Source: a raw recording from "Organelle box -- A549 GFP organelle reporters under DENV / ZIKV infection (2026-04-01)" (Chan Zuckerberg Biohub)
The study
Live A549 human lung adenocarcinoma cells, each well carrying one GFP-tagged organelle marker (SEC61B, TOMM20, EEA1 or CLTA), were imaged in 3D every 6 h on a spinning-disk confocal, uninfected or after dengue or Zika virus was added.

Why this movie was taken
It is one of 17 Zika fields with the EEA1 marker (wells C5, C6; this one is C5), in a collection made to compare organelles between infected and uninfected wells; it was not chosen for what it shows. Left: GFP-EEA1, marking early endosomes, as a maximum projection that may not span the full cell depth, reduced in size, gamma 0.7, fixed contrast; the brightest parts can saturate. Right: label-free phase of the same field, one plane, reconstructed from brightfield. 0.352 µm per pixel. Four frames, at 0, 6, 12 and 18 h after the first; filming began a few hours after virus was added, dose not given. No channel shows which cells are infected. Cells can move, divide or detach unseen between frames. Bleaching, drift and focus are uncorrected. Fields of one well may overlap and are not independent replicates.

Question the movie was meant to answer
In a Zika-exposed well, do the number, brightness or distribution of EEA1 spots, or the shape and density of the cells, change over 18 h, and if so how?

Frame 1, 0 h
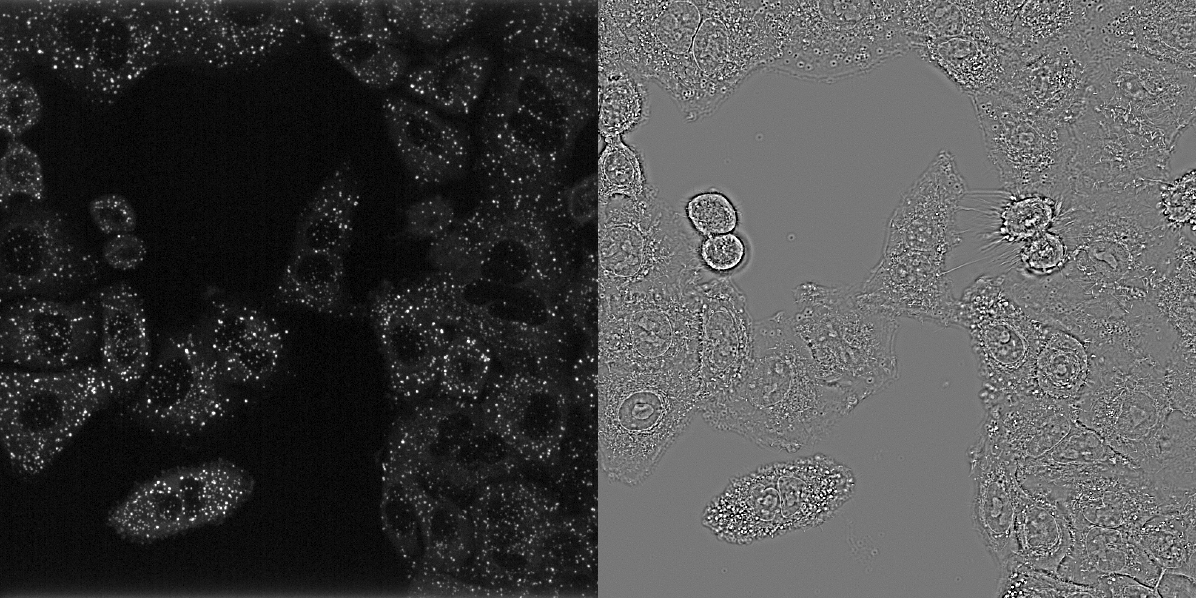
These A549 cells are an epithelial-like lung line growing as an incomplete sheet, and GFP-EEA1 marks their early endosomes, the first sorting stations for internalised cargo. EEA1 cycles between the cytosol and endosome membranes, where it binds Rab5 and the lipid PI3P and tethers vesicles for fusion. Spot number and brightness therefore reflect endosome abundance, size and EEA1 recruitment together. In other work, Zika enters through clathrin-coated pits, meets EEA1 endosomes within minutes, fuses from acidified late endosomes (PMC6500006) and then replicates on ER membranes. With virus added hours ago, the movie mainly probes later effects on endosomes and cell survival, rather than first entry.

The system looks active and largely healthy now. Most cells are flat and spread around open substrate, with discrete endosomes scattered through the cytoplasm over a faint cytosolic pool. Nuclei exclude that pool; spots overlying them probably lie above or below, merged by projection. Two pairs of rounded, phase-bright cells look like recently divided daughters. The pair in the open space keeps bright endosomes, whereas the pair anchored by retraction fibres is mostly diffuse. A third, less rounded pair at the gap margin is still joined at a narrow neck, so proliferation is probably continuing. One cell cut by the far-right edge is already rounded and knobbly. An isolated elongated cell, or closely apposed pair, has two adjoining nuclei, densely packed bright endosomes and a coarsely granular cytoplasm, which could reflect stress, its thickness or ordinary variation. Nothing here identifies infected cells, so this is a reference state, not a pre-infection baseline.

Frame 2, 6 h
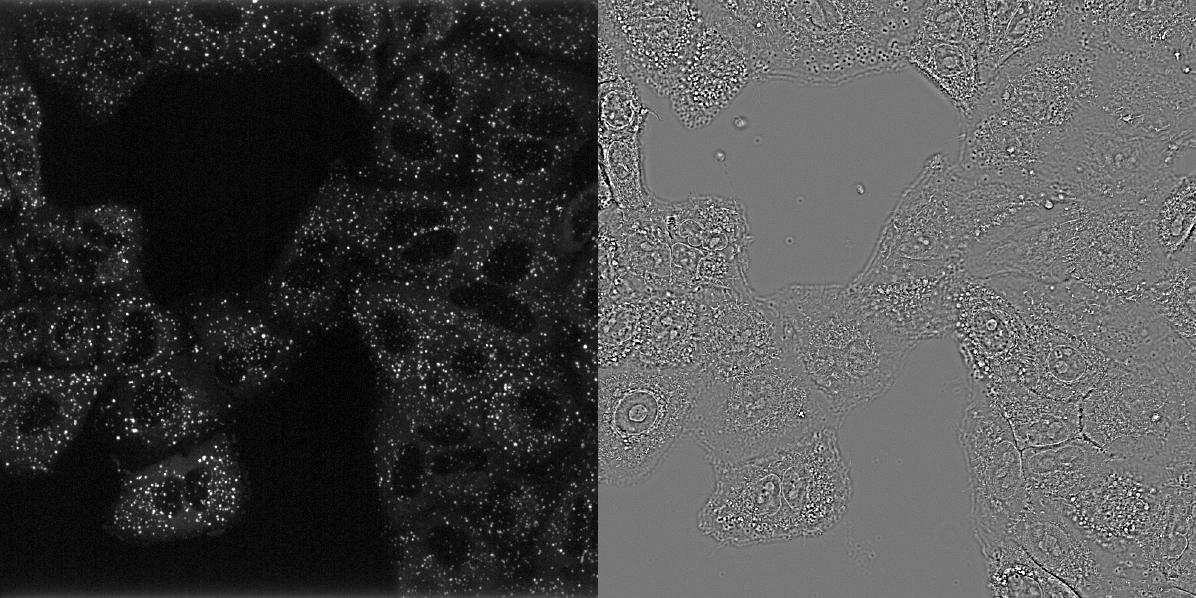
The sheet is spreading and closing its gaps, with no sign yet of cell loss; the upper gap falls from about 5,600 to 4,700 µm². The rounded pairs are gone and flat cells lie where they were: the pair in the open space appears to have settled against the neighbouring sheet, and the fibre-anchored pair has merged into a continuous layer. This fits daughters re-adhering after mitosis, although six unseen hours prevent certain tracking. The knobbly cell at the far right has also flattened and shows a clear nucleus, so its rounding was not yet death. Cells between the two sheets now form a broader bridge, probably through lamellipodial crawling and new contacts.

EEA1 endosomes remain discrete and dispersed, without general perinuclear clustering or swelling. Across the field their density over cell area rises slightly, from about 73 to 81 per 1,000 µm², so spreading has not thinned them overall. Beside the lower gap, a compact cell that held its endosomes in a ring around the nucleus at 0 h has spread and scattered them, showing that cell shape can set such a pattern. The isolated cell has broadened and reached its neighbours, weakening the stress interpretation; it keeps its bright endosomes, strong cytosolic pool and two adjoining nuclei, so it may be binucleate or a closely apposed pair. A few other cells look more granular, which is not specific to infection.

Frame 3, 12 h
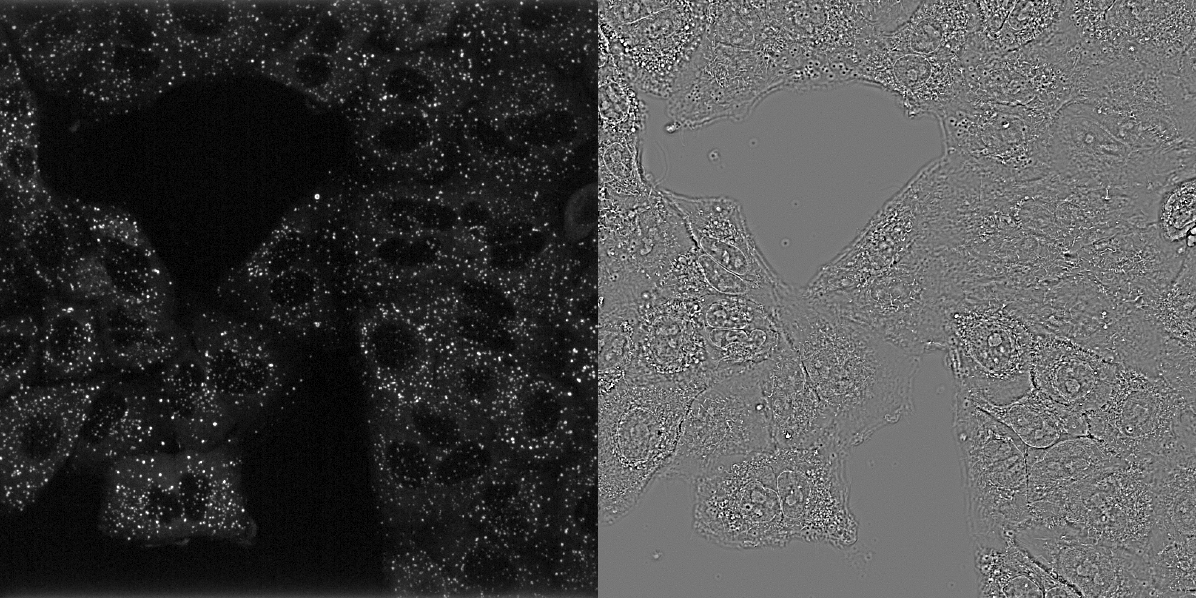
The cells keep spreading and tightening the sheet, again without obvious cell loss. The upper gap has shrunk to about 3,600 µm² as cells on both sides moved inward and joined above the bridge, while a bridge cell pushes a broad, thin, almost endosome-free lamella into the lower gap. Several upper-gap margins are now smooth and straight or gently curved, suggesting actomyosin tension along the edge as well as crawling. Beneath the bridge, two smaller nuclei lie near where one large nucleus was, perhaps after an unseen division, though neighbour rearrangement could explain this. Beside the lower gap, a smooth crescent has opened between one cell's granular body and its neighbour, so that cell's thick part may be pulling back.

EEA1 endosomes stay discrete and dispersed, and their density over cell area is unchanged from 6 h, so any infection has not produced an obvious field-wide collapse or swelling of early endosomes. The bright cell still has two nuclei within an apparently continuous cytosolic pool, but a fine line between the nuclei in phase leaves binucleation and a tightly joined pair both possible; it keeps its dense endosomes while spreading. The compact cell at the far right, flattened at 6 h, has become rounder again, with diffuse EEA1 and few spots, as before. Its nucleus still excludes the pool, so it has not passed nuclear-envelope breakdown, and small phase-bright globules beside it suggest blebs or debris; it could be detaching or under stress.

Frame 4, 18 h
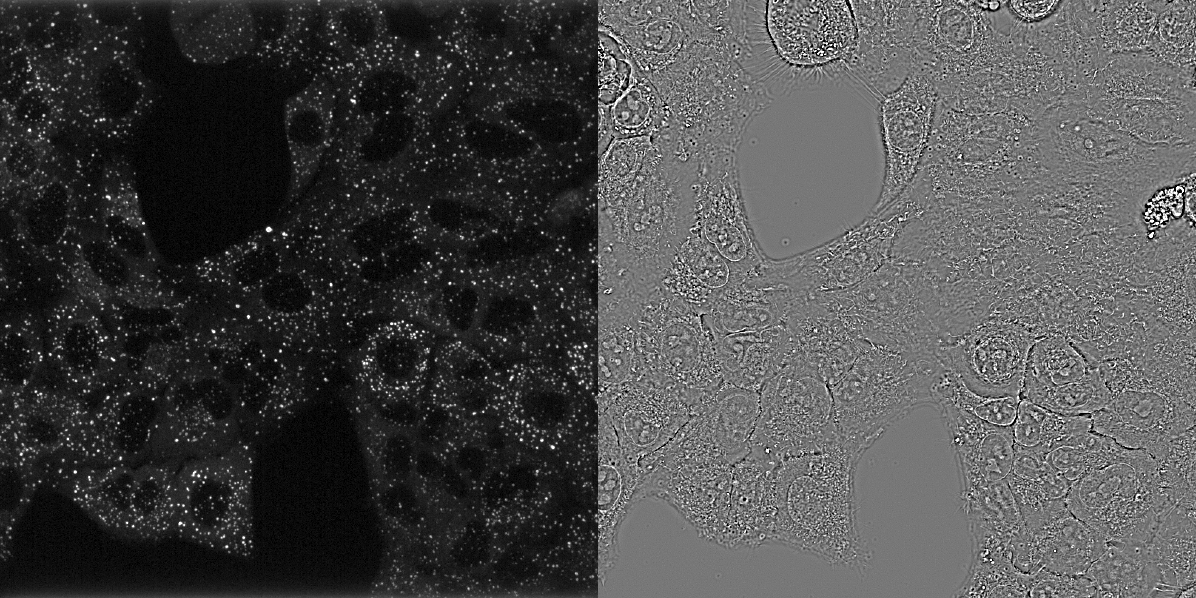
The sheet keeps closing its gaps and grows denser: cells cover about 88% of the field against 73% at the start, and nuclei in view have risen from roughly 40 to 60, through division and probably some immigration. The upper gap has shrunk to an oval of about 2,100 µm² with smooth, curved margins, consistent with crawling plus actomyosin tension, and cells now continue the sheet along its left side. At its top, a large cell has rounded up on radiating retraction fibres. Its EEA1 is mostly diffuse, with many small, dim spots and few bright ones, so it is probably entering mitosis, though detachment is possible. A second rounded cell is cut by the upper field edge. At the far right lies a shrunken, coarsely blebbed, phase-bright body, the first likely cell death. It may be the compact cell seen there earlier, but another cell now lies against it, so its origin is uncertain, and infection need not be the cause.

Most cells keep discrete, dispersed endosomes whose typical brightness, size and density match those at 12 h. The bright cell's place now holds one large nucleus and two small close ones with a junction between them; perhaps one of an apposed pair divided, but this was not seen. The cell beside the lower gap, whose thick body had drawn in by 12 h, now crowds endosomes around its nucleus, a local change that fits compaction and is not specific to Zika. Over 18 h, spreading and crowding dominate, without a field-wide endosomal collapse or swelling; without infection labels a viral effect cannot be isolated.

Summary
EEA1 reaches early endosomes by binding Rab5 and PI3P and tethers them for fusion, so its spots report endosome abundance, size and EEA1 recruitment together. Throughout, most A549 cells keep discrete, dispersed endosomes over a weak cytosolic pool, while the sheet around them reorganises. At 0 h the cells border wide gaps, and two rounded pairs look like new daughters. By 6 h flat cells occupy those places and the bridge between the sheets has broadened. At 12 h a bridge cell extends a thin lamella nearly free of endosomes, and by 18 h the upper gap is a smooth oval of about 58 by 46 µm. The isolated cell with dense endosomes shows two adjoining nuclei from 0 to 12 h and dims gradually as it spreads and joins its neighbours. At 18 h its place holds one large nucleus and two small ones separated by a junction, so it may have been an apposed pair of which one divided, or a binucleate cell. Also at 18 h, a large cell has rounded up and a blebbed body is probably a dying cell.

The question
The movie answers this partly. Cells spread from 73% to 88% of the field, the upper gap shrinks from about 5,600 to 2,100 µm², and nuclei in view rise from roughly 40 to 60, with one likely death by 18 h. Detected EEA1 spots rise from about 2,400 to 3,200, mostly because cells cover more area: density goes from 73 to 81 per 1,000 µm² by 6 h, then stays flat. Typical spot brightness and size hardly change, and there is no field-wide clustering, swelling or visible bleaching. Three uninfected fields from two other wells also spread, kept dispersed endosomes of steady brightness and contained rounded cells, so the main changes here are not specific to Zika. Their spot density rose 18–38%, against 2–13% in this and two other Zika fields. With so few wells, and similar final densities, this is only a hint. Infected cells are unmarked and filming began after virus was added, so a subtle effect, or one in a few cells, could be missed.

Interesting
1. The upper gap's margins become smooth and curved at 12 and 18 h. In other epithelia, crawling and a shared actomyosin cable close gaps together, depending on gap shape (PMC4510701). An uninfected field also ends with a smooth oval gap, so virus is not needed. Confidence in the mechanism is moderate; image F-actin and phospho-myosin, cut the edge with a laser and measure recoil, or inhibit myosin II.

2. The rounded cell at 18 h has mostly diffuse EEA1 with dim spots, and the fibre-anchored pair at 0 h was similar, whereas the pair in the open space had bright spots. EEA1 may leave endosomes during mitosis and return afterwards, or endosomes in rounded cells may lie outside the projected depth. The contrast is clear but its cause is not; take full-depth stacks every few minutes with DNA and Rab5 or PI3P markers.

3. A cell beside the lower gap crowds endosomes around its nucleus at 18 h, after its thick body drew in by 12 h. Its neighbour had a weaker ring at 0 h that scattered as it spread, which favours cell shape. Dynein transport or infection remain possible; in other work, Zika reorganises central ER (PMC7708840). Confidence in the pattern is good, but in a viral cause low. Stain for Zika envelope or double-stranded RNA afterward, and compare radial EEA1 profiles with uninfected wells.

